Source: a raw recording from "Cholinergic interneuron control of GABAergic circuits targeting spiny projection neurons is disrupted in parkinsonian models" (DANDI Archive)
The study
The authors ask how striatal cholinergic interneurons act on GABAergic circuits that target spiny projection neurons, and compare healthy mice with mouse models of Parkinson's disease.

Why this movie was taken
It is one of many repeated trials imaging acetylcholine signals in control and Parkinson's-model slices. This one is from a male control C57BL/6 mouse (mouse 3 of its group, slice 1, field 3, trial 3): striatum in a live 280 µm sagittal brain slice, two-photon imaging at 920 nm. GRAB-ACh3.0 is a membrane sensor that brightens when it binds extracellular acetylcholine. Left: fluorescence, fixed contrast. Right: dF/F against the 3 s before the pulse, from -20% (black) to +150% (white). The disc is 50 µm across; black corners and central dot are unscanned. The clip has 177 frames over 0 to 9.042 s, about 51 ms apart. One electrical pulse is logged at 4.95 s, from a bipolar electrode outside the field. Frames are smoothed over three, so timing is slightly blurred; the right panel is also spatially smoothed. Fine flicker is photon noise. Motion and bleaching are uncorrected. Any drug in this trial is not stated. No structures are labelled.

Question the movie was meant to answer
Does sensor fluorescence change around the time of a single pulse, and if so when, where and for how long?

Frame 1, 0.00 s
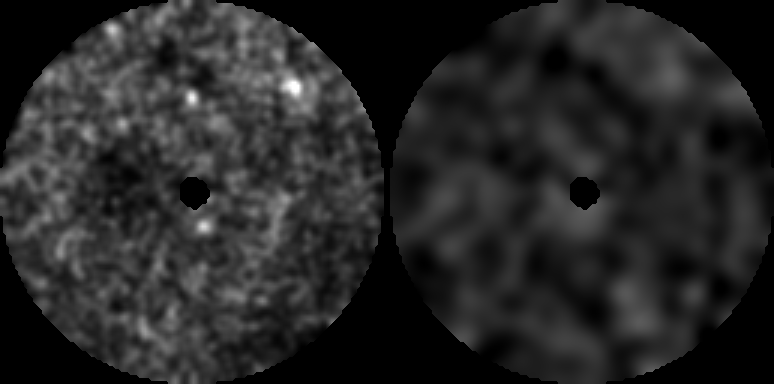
The striatal neuropil here is at rest, about 5 s before the pulse, and dF/F sits near zero across the disc, with patchiness that single-frame photon noise can explain. In striatum generally, cholinergic interneurons are only 1-2% of neurons, but their dense axons supply most of the acetylcholine. They fire spontaneously, often even in slices, and acetylcholinesterase rapidly breaks down what they release, while muscarinic autoreceptors restrain further release. Acetylcholine acts on nicotinic receptors on GABAergic interneurons and dopamine axons, and on muscarinic receptors on spiny projection neurons and nerve terminals.

GRAB-ACh3.0, built on a muscarinic receptor, sits in the membrane and reports extracellular acetylcholine. Its fine-grained fluorescence fits densely packed dendrites, axons and other processes cut in cross-section. The dim patch beside the disc centre is probably a cell body or fibre bundle with little sensor membrane, and the few bright, compact spots may be strongly expressing processes or autofluorescent granules. Resting fluorescence mixes sensor abundance with any ambient acetylcholine, so it cannot give the tone.

The pulse should excite cholinergic axons directly, and possibly other fibres that recruit the interneurons. The test is how much acetylcholine this healthy tissue releases, how widely, and how fast it clears.

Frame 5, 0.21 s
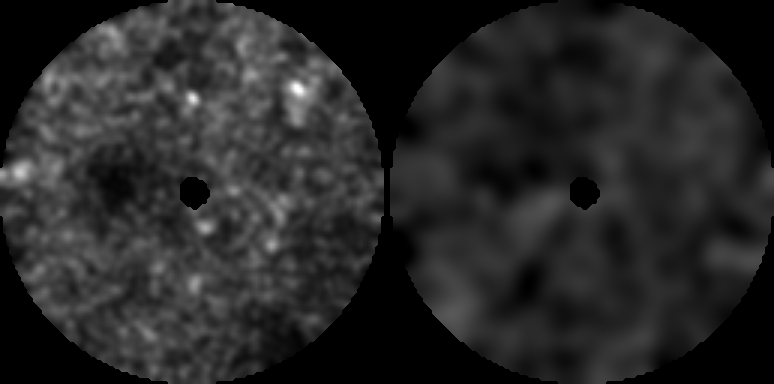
The striatal neuropil stays at rest, with no rise in extracellular acetylcholine that stands out from noise. The faint dF/F patches shift within a few frames and never build into a spreading or shared increase. Some last two or three frames, but smoothing over time would make noise do that too.

The dim patch beside the disc centre and the brightest compact spots hold their places, which supports their being real structures. The GRAB-ACh3.0 signal dips repeatedly around the dim patch, probably because so little sensor there makes the ratio noisy, and not because acetylcholine falls locally.

This quiet does not show that the cholinergic interneurons are silent. Their ongoing firing could maintain a steady low acetylcholine level that is already part of the baseline, and release from single axonal sites, quickly cut short by acetylcholinesterase, could be too small or brief to detect here. Any synchronous release across the field should stand out against this background.

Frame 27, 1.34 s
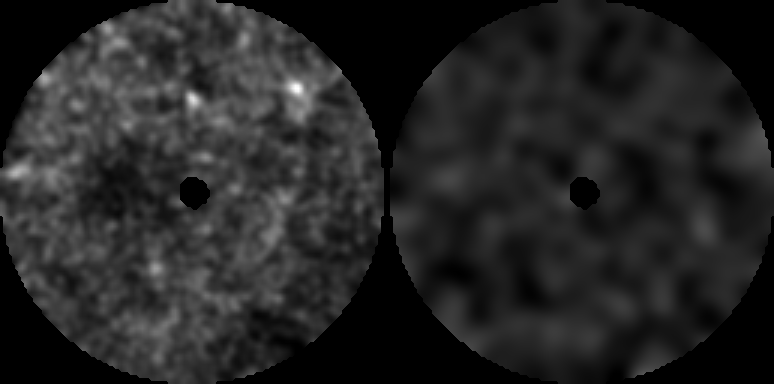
Extracellular acetylcholine stays near its resting level across this patch of striatum, with no field-wide release. The one exception worth naming is local. A spot of neuropil 5-6 µm across, well away from the dim patch, brightens by about 20-35% from roughly 0.95 to 1.3 s, holds its place, does not spread, and is gone by 1.34 s. That outlasts what three-frame smoothing gives a single noisy frame, so a small release from one stretch of cholinergic axon is possible. Noise is not excluded, because it is only modestly stronger than the largest chance fluctuations.

Cholinergic interneurons in slices often fire at a few spikes per second, so axons here could well have carried several spikes during this second. If so, most of their firing was probably too poorly synchronised, or each release too small and too quickly hydrolysed, to lift the sensor signal visibly. Silent axons would look the same.

This interval comes before the 3 s reference window, and GRAB-ACh3.0 starts it only about 3-4% above that reference and sinks slowly. Such a smooth loss over the whole field is more like mild bleaching than a change in acetylcholine tone. A second sensor-poor area near the disc edge also persists, probably another soma or fibre bundle.

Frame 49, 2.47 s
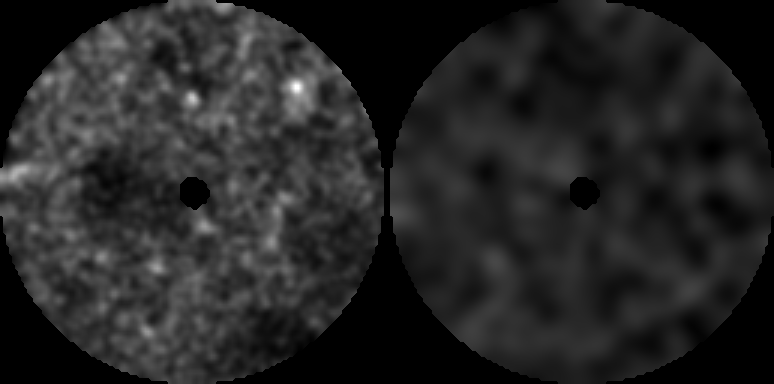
Extracellular acetylcholine in this striatal patch still shows no detectable release event or sudden field-wide fall. GRAB-ACh3.0 patches continue to come and go without spreading, and the deeper dips recur mainly where resting fluorescence is low, as expected of a noisy ratio where there is little sensor.

A synchronous burst of the cholinergic interneurons should lift the whole field. A shared pause could lower it, but only if ambient acetylcholine were high enough to keep some sensor bound, so the absence of a dip says little about tone. From about 1.95 s the frames belong to the reference window itself, so a near-zero average is partly built in. The field does not step at that boundary. It only continues a slow loss of about 1% per second, which is probably bleaching and is far smaller than a synchronous release should be.

The compact bright spots and a short streak at the disc edge stay in place, so the tissue has not drifted appreciably. The streak is probably a sensor-rich neurite.

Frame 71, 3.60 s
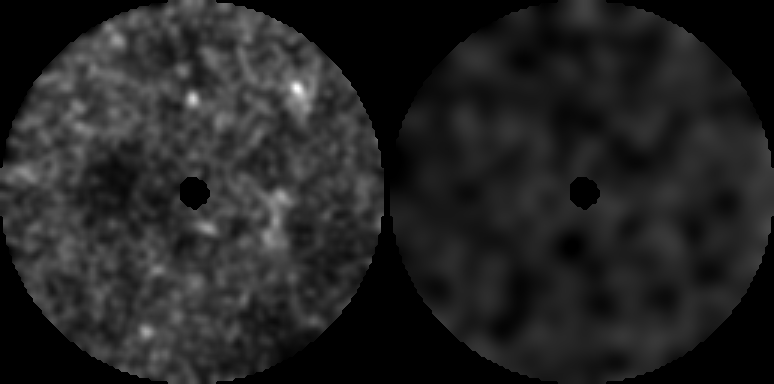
Extracellular acetylcholine in this striatal patch stays at rest, with no release event or shared fall that stands out from noise. The clearest GRAB-ACh3.0 patch, an elongated one in the neuropil near the disc edge at 3.39 s, is gone by 3.60 s and leaves no spreading or decaying signal, so photon noise explains it as well as a small local release would. The sensor-poor areas and compact bright spots keep their places. The edge streak looks fainter at 3.60 s, but it has flickered throughout, so this is not evidence of a local fall in acetylcholine.

The continued quiet matters for the coming pulse, because recent release can restrain the next one, partly through muscarinic autoreceptors. That restraint seems to pass within seconds: in other striatal slices a single cholinergic interneuron driven every 5 s released acetylcholine each time (PMC10611775). No synchronous release has been visible for 3.6 s, so the axons probably carry little depression from a recent burst, though unsynchronised spontaneous firing could still hold release partly in check.

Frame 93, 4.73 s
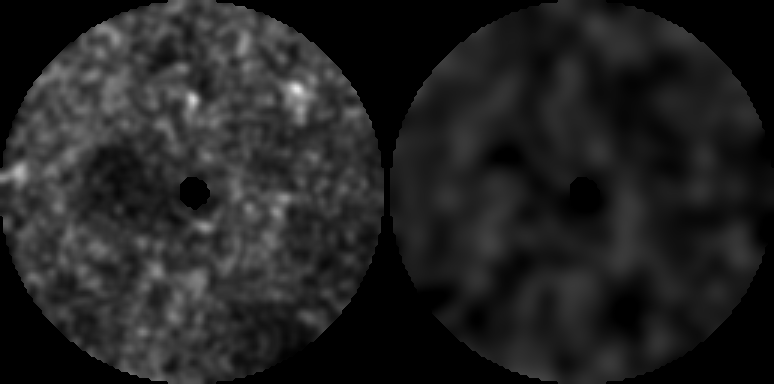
Extracellular acetylcholine in this striatal patch remains at its resting level up to about 0.2 s before the pulse, with no field-wide rise or fall. Faint GRAB-ACh3.0 patches appear in the neuropil at 4.16 s and beside the unscanned centre at 4.37 s, but neither persists or spreads. The coarser mottling at 4.73 s mixes gains and dips without a clear shared shift, so it is probably noise as well. The edge streak is bright again from about 3.7 s, which supports the view that its dimming at 3.60 s was flicker.

The cholinergic axons therefore approach the pulse without a visible synchronous release, and a rise after 4.95 s would be hard to attribute to spontaneous activity already under way. In other preparations this sensor brightens over roughly a tenth of a second and dims more slowly. In other striatal slices a drug that inhibits acetylcholinesterase prolonged its decay (PMC13449880), so any decay here will reflect both clearance of the transmitter and sensor unbinding.

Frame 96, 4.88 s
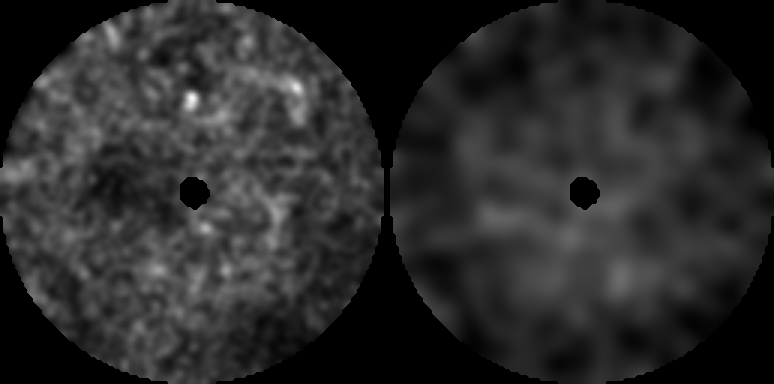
Extracellular acetylcholine appears to be starting to rise in this striatal patch. After staying flat through 4.83 s, GRAB-ACh3.0 brightens at 4.88 s across a broad central area, by roughly 15-30%, whereas the earlier patches were scattered. The rise spans neuropil on several sides of the unscanned centre, so it suggests many cholinergic release sites acting together and not one varicosity.

The rise precedes the logged 4.95 s pulse, but three-frame smoothing can pull signal from the next frame into this one, so it is almost certainly the start of the evoked response. In trials from other fields and mice of this study the same early, central brightening falls in the same frame or the next, which spontaneous release would not do. The pulse probably fired cholinergic axons directly, and the averaging understates the first step.

The outer rim remains near baseline. This need not mean that release begins centrally, because an inward spiral scan would sample the centre later in the frame; the next frames should show whether the rim catches up.

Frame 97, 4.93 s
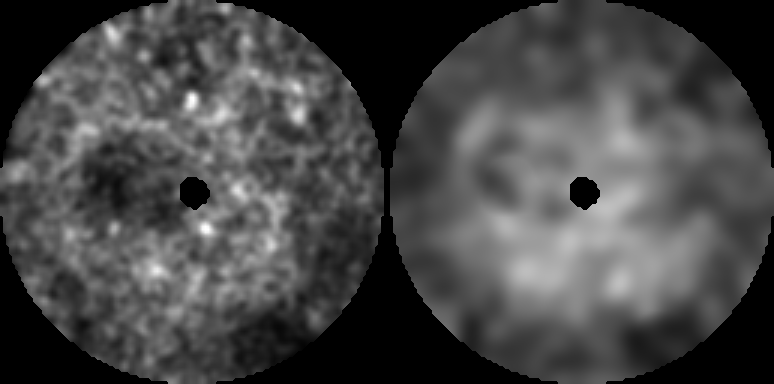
Acetylcholine is now rising steeply across this striatal patch. GRAB-ACh3.0 has gone from roughly 15-30% above baseline to about 40-95% in the central neuropil within one frame, far beyond any earlier flicker. So many sites lighting up together fits near-synchronous release from the dense cholinergic axon mesh, with acetylcholine outpacing acetylcholinesterase for now.

The outer neuropil has begun to follow, mostly by 10-40%. That fits a scan in which the pulse landed partway through a frame, after the rim was sampled, with smoothing carrying the signal earlier. It favours an evoked response over spontaneous release, and the centre-to-rim gradient need not be acetylcholine spreading outward.

The dim patch beside the centre stands out more as the neuropil around it brightens. Its proportional rise looks weak partly because the ratio is damped where resting signal is low. In plain fluorescence the patch as a whole gains about 65%, much like its surroundings, and only its core seems to lag. That still suits a soma or fibre bundle with little sensor membrane, though less local release at the core is possible. The brightest dF/F patches may reflect clustered release sites or uneven sensor and noise.

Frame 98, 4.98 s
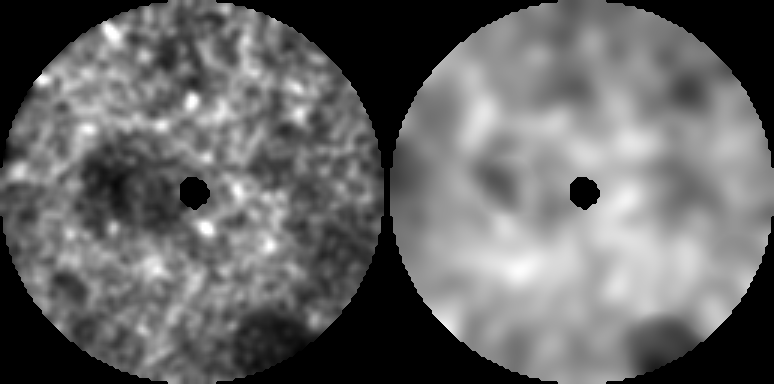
Acetylcholine is now raised across nearly the whole striatal patch. GRAB-ACh3.0 reaches about 65-125% above baseline in the central neuropil, and most of the outer neuropil has jumped from 10-40% to roughly 50-95%. The rim catching up within one frame favours the scan-order explanation over acetylcholine spreading outward from the centre. Release sites throughout the field therefore probably fired together, as expected if one pulse recruits many overlapping cholinergic axons. The central gain is smaller than in the previous step, so the sensor is nearing its peak there, and since smoothing stretches the rise, the true climb was probably mostly over within a frame of the pulse.

The sensor-poor area at the disc edge now stands out as a rounded profile about 10 µm across, rising only about 25% on a ratio damped where tissue is dim and about 40% in plain fluorescence, still well below its surroundings. With the similarly weak core of the patch beside the centre, it fits the size of a spiny projection neuron soma, though a fibre bundle remains possible. Acetylcholine is probably released into the neuropil around such bodies, and their weak signal need not mean they escape it.

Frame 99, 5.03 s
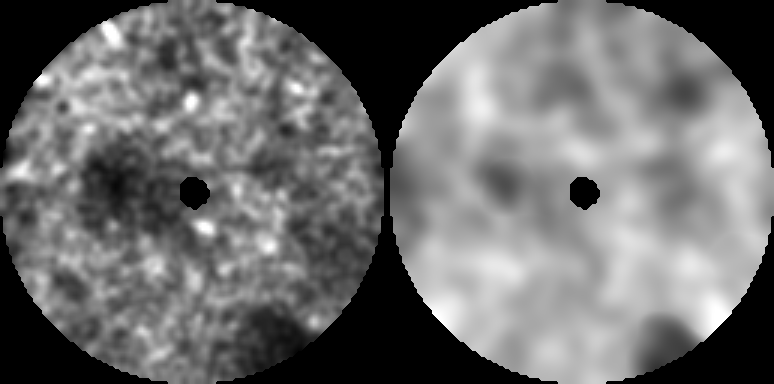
Acetylcholine signalling in this striatal patch is now at its peak as a whole, and the steep rise has ended. GRAB-ACh3.0 in the outer neuropil climbs further, to about 65-120% above baseline and to the display ceiling beside the soma-sized profile at the disc edge. The central neuropil has already begun to fall, its average slipping from about 100% to 90%. That staggering fits the same brief transient sampled at different times within each frame.

The turnover suggests that most release came in one short burst after the pulse. The acetylcholine itself may already be falling, because acetylcholinesterase can act within milliseconds while the sensor lets go more slowly.

The soma-sized profile rises only about half as much as the neuropil even allowing for damping of dim areas. Low resting fluorescence alone does not explain this, since another dim area near the rim brightens by about 100%. A small spot in the outer neuropil also barely responds, yet it is one of the brightest at rest, so its light probably comes mostly from something other than responsive surface sensor. These persistent differences probably reflect where responsive sensor membrane and release sites lie, more than noise.

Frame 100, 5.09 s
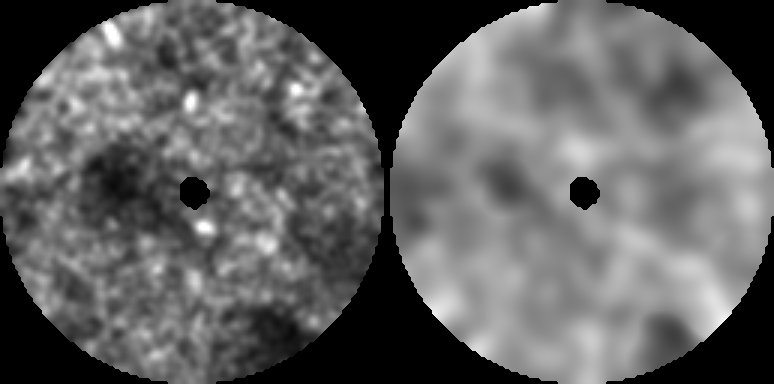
Acetylcholine signalling in this striatal patch has passed its peak and is falling, only about 0.14 s after the logged pulse. GRAB-ACh3.0 drops across the central neuropil, from roughly 65-115% to 50-95% above baseline, continuing the slip that began there in the last frame. Much of the outer neuropil also dims, but parts of the rim still sit near 90-120%, as expected if each frame samples the rim earlier in the transient.

This early turnover suggests that release has largely stopped and that acetylcholinesterase now outpaces any remaining input. The free transmitter has probably fallen further than the sensor shows, because bound GRAB-ACh3.0 lets go more slowly.

The soma-sized profile and the core of the dim patch stay weak, at about 35-40% on the damped ratio and 40-50% in plain fluorescence. A weaker strip now trails from that core toward the centre, where resting fluorescence is also low, so it may be a process or fibres with little sensor, though the weak response itself could be noise.

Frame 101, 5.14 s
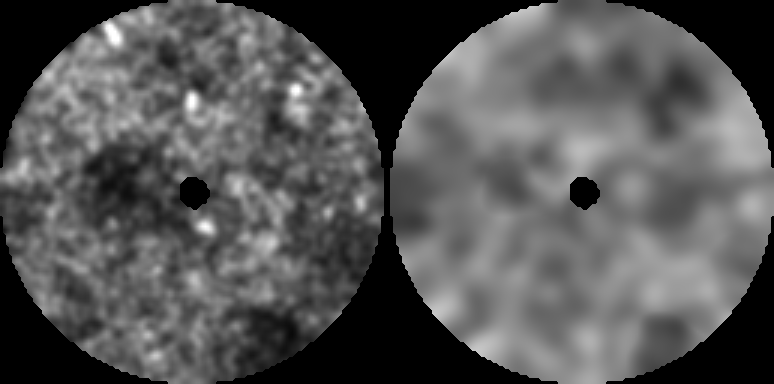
Acetylcholine signalling is now falling across the whole striatal patch, rim included, about 0.2 s after the pulse. GRAB-ACh3.0 in the central neuropil slips to about 40-80% above baseline and the outer neuropil to about 40-85%, and the wedge beside the soma-sized profile, near the display ceiling two frames ago, falls to roughly 70-85%. The rim's delayed fall mirrors its delayed rise, as one shared transient sampled in scan order would produce.

No second rise interrupts the decline, so the pulse has not visibly triggered a further round of synchronous release. In other striatal slices a drug that inhibits acetylcholinesterase prolonged this sensor's decay (PMC13449880), so the slope probably reflects hydrolysis as well as sensor unbinding. Muscarinic autoreceptors may now be restraining further release, but the trace cannot show that.

The soma-sized profile stays at about 35% on the damped ratio and 50% in plain fluorescence, losing contrast mainly because its surroundings dim. The weak strip from the dim patch is no longer continuous, so its low response at 5.09 s was probably noise.

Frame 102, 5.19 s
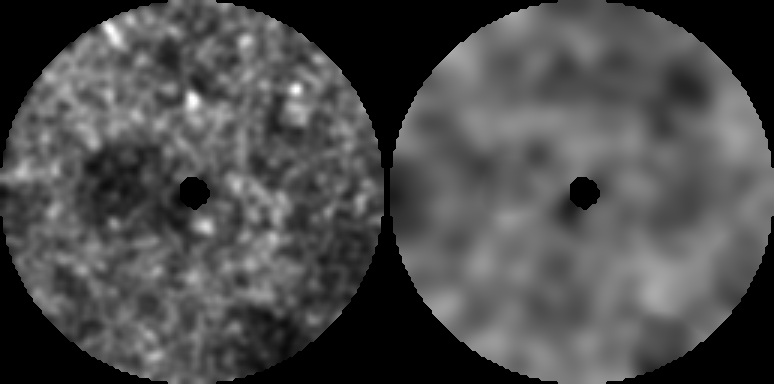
Acetylcholine signalling keeps fading across the striatal patch, about 0.24 s after the pulse, losing about a fifth of its remaining height in this frame, the same proportion as in the step before. GRAB-ACh3.0 now averages about 50% above baseline in both the central neuropil and the rim, mostly 30-70%, so scan order no longer separates them. A constant fractional loss is what a single clearance step would give, with no sign of continued release holding the signal up. Sensor unbinding and removal of acetylcholine by acetylcholinesterase could each set that rate, and this trace cannot tell which.

The neuropil near the soma-sized profile still holds about 70-85%, in the same area that responded strongly at the peak. Denser release sites or more responsive sensor there would both explain this. The small weak spot in the outer neuropil also persists. It is bright at rest, so it probably marks autofluorescence or sensor that acetylcholine cannot reach. A new near-baseline spot beside the unscanned centre lies in dim tissue and is probably noise, not faster local clearance.

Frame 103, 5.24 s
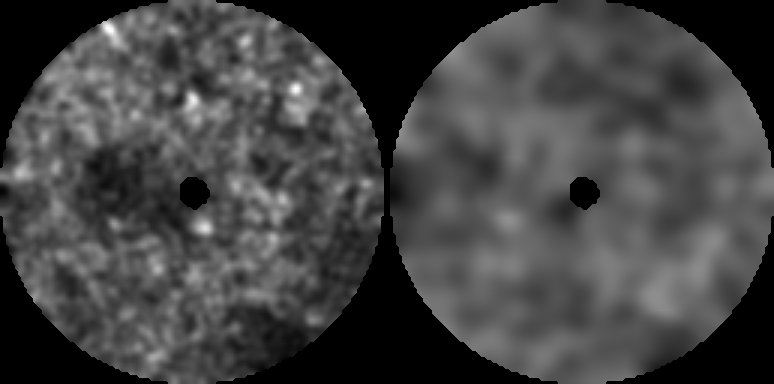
Acetylcholine signalling continues to decay across the striatal patch, about 0.29 s after the pulse, and is now below half its peak in most places. GRAB-ACh3.0 averages about 40% above baseline in centre and rim alike, mostly 25-55%. The two still match, as expected when the decline is slow enough that scan order matters little.

The decline fits one brief release followed by clearance and sensor unbinding, with no visible rebound. Nicotinic receptors probably met their strongest acetylcholine much earlier, whereas slower muscarinic signalling could outlast this trace.

The neuropil near the soma-sized profile still leads at about 55-70%, which supports a real local difference. The near-baseline spot beside the unscanned centre remains for a second frame. It could be a sensor-poor structure, though smoothing can carry noise between frames.

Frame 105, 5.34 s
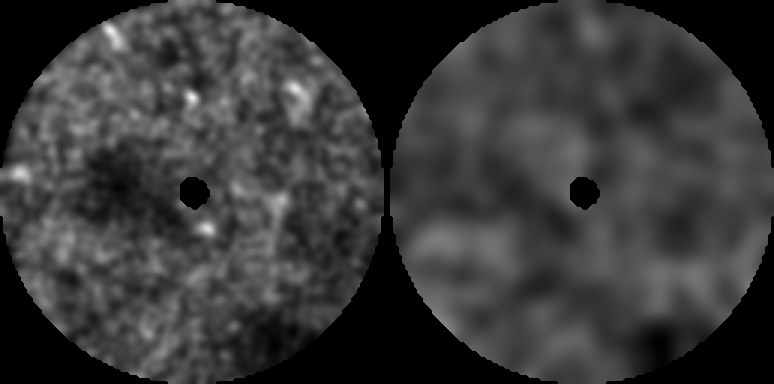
Acetylcholine signalling is still decaying but has not yet returned to rest, about 0.39 s after the pulse. GRAB-ACh3.0 averages about 25% above baseline, mostly 10-40%, after losing about a fifth of what remained in each of the last two frames. Having roughly halved within about 0.2 s of its peak, the signal keeps to that steady proportional fall, which a single exponential with a time constant near 0.22 s describes. Sensor unbinding and clearance after one burst would together give this, and nothing yet calls for a slower tail of residual acetylcholine.

The neuropil beside the soma-sized profile stays above most of the field, at about 40-55%, but a patch on the opposite side of the disc now matches it, so its lead is narrowing toward noise. The soma-sized profile drops to baseline or slightly below, probably because its sensor-poor ratio is noisy rather than because acetylcholine fell below rest.

A weak band again joins the dim patch's core to the spot beside the unscanned centre. It lies over a strip that is dim at rest, so a sensor-poor process or fibre is plausible there, although its low response comes and goes.

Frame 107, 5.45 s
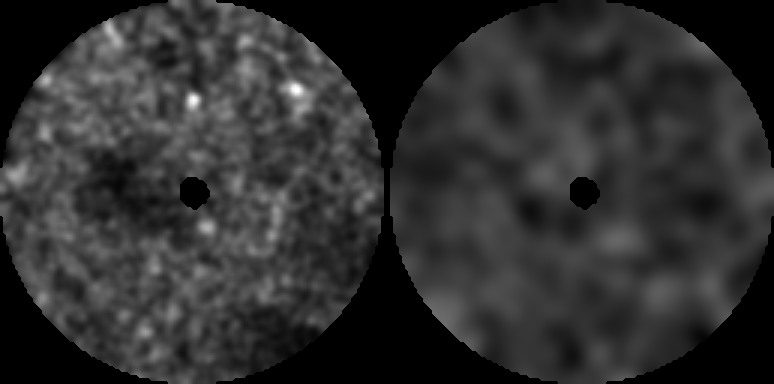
Acetylcholine signalling has nearly returned to rest, about 0.5 s after the pulse. GRAB-ACh3.0 in much of the neuropil eases from roughly 20-40% to 10-25% above baseline over two frames, under a quarter of its peak. Rim and centre fade together, with no second release. The small remainder is probably sensor still letting go of acetylcholine, though weak ongoing release could add to it.

After a synchronous burst, cholinergic interneurons can pause their firing. If ambient acetylcholine were high enough to matter, a pause could pull the sensor below its resting level. No shared undershoot has appeared, but the decaying tail could still mask a small one.

The neuropil near the soma-sized profile keeps only a faint lead, now matched by passing patches elsewhere. The profile itself is back slightly above baseline, so its dip at 5.34 s was noise. The weak band beside the unscanned centre has broken into spots, leaving its identity as a process unsettled.

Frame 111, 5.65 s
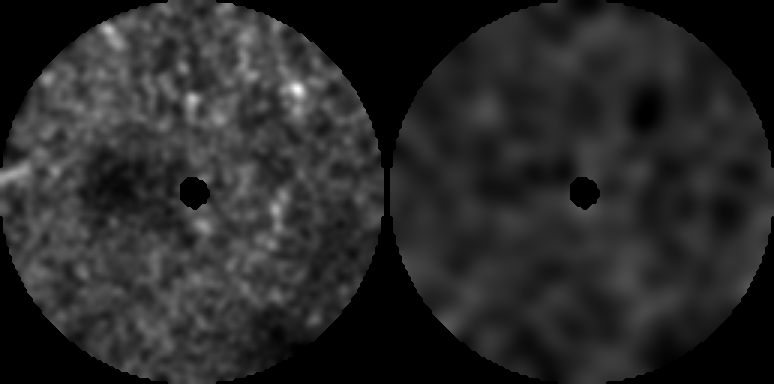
Acetylcholine signalling has almost returned to rest across the striatal patch, about 0.7 s after the pulse. GRAB-ACh3.0 in most of the neuropil eases from roughly 10-25% to 5-15% above baseline over four frames, with rim and centre fading together. This slow final approach fits the last bound sensor letting go, although a little ongoing release could hold up the tail. No second synchronous release appears, so the circuit activity set off by the pulse has not visibly re-excited the cholinergic axons.

A compact dip below baseline appears in the outer neuropil at 5.60 s and deepens at 5.65 s. With smoothing linking those frames it is probably noise, and it is too local to indicate a shared pause in cholinergic firing. The weak signal between the dim patch and the unscanned centre has moved to a different place, so that weakness is probably ratio noise. The strip beneath it nevertheless stays dim at rest, so it may still be a fixed structure with little sensor.

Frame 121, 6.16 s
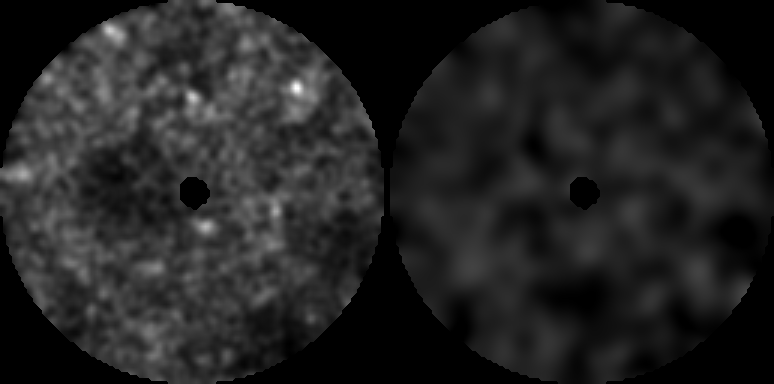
Acetylcholine signalling has settled back to about its resting level in this striatal patch, roughly 1.2 s after the pulse. GRAB-ACh3.0 loses its last shared elevation gradually, from about 5-15% above baseline at 5.65 s to near zero across most of the neuropil by about 6.0-6.2 s, leaving patchy gains and dips like those before the pulse. A near-complete return argues against acetylcholine lingering at levels the sensor can resolve. It does not show how much of the earlier tail was transmitter and how much was sensor still unbinding.

The cholinergic axons show no second synchronous release. Nor does the field fall together clearly below rest, so a pause in interneuron firing, if one occurred, left no detectable trace; low ambient acetylcholine or the decaying tail could hide it.

The compact dip in the outer neuropil at 5.65 s is gone by 5.75 s, which supports noise. The dark spot near the rim at 6.16 s lies where resting fluorescence is low and is probably noise too. The edge streak and compact spots keep their places, so tissue drift is unlikely to explain the return.

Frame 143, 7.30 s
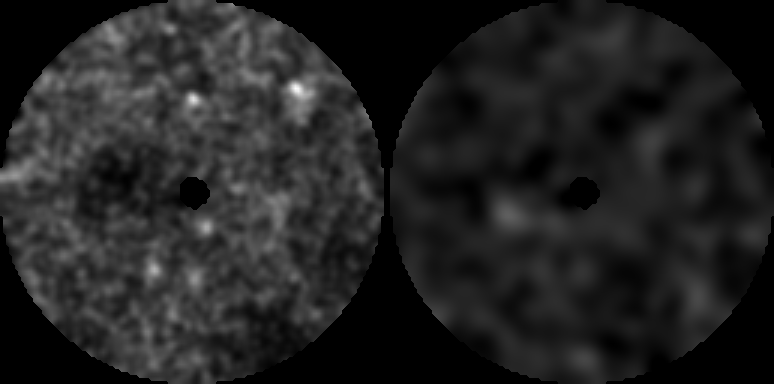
Extracellular acetylcholine stays at its resting level in this striatal patch from about 1.2 to 2.35 s after the pulse, with no late release and no shared fall. GRAB-ACh3.0 remains near baseline across the neuropil, so the single pulse caused one transient and no lasting change in tone that the sensor can resolve. Cholinergic interneurons can fire in rebound after a pause, but any such firing here was too weak or too poorly synchronised to show.

A return to rest does not mean the axons have recovered. In other striatal slices a single interneuron driven every 5 s released acetylcholine each time (PMC10611775), but shorter intervals after a field-wide burst are a different case, and only a second pulse could test that here.

The brighter patch at the margin of the dim patch at 7.30 s, up to about 40% above baseline, is absent at 7.09 s and stays confined. It lies in sensor-poor tissue, so it is probably noise, though a small local release is possible. The dark rim spot from 6.16 s lingers at 6.37 s and is gone by 6.52 s, which supports noise.

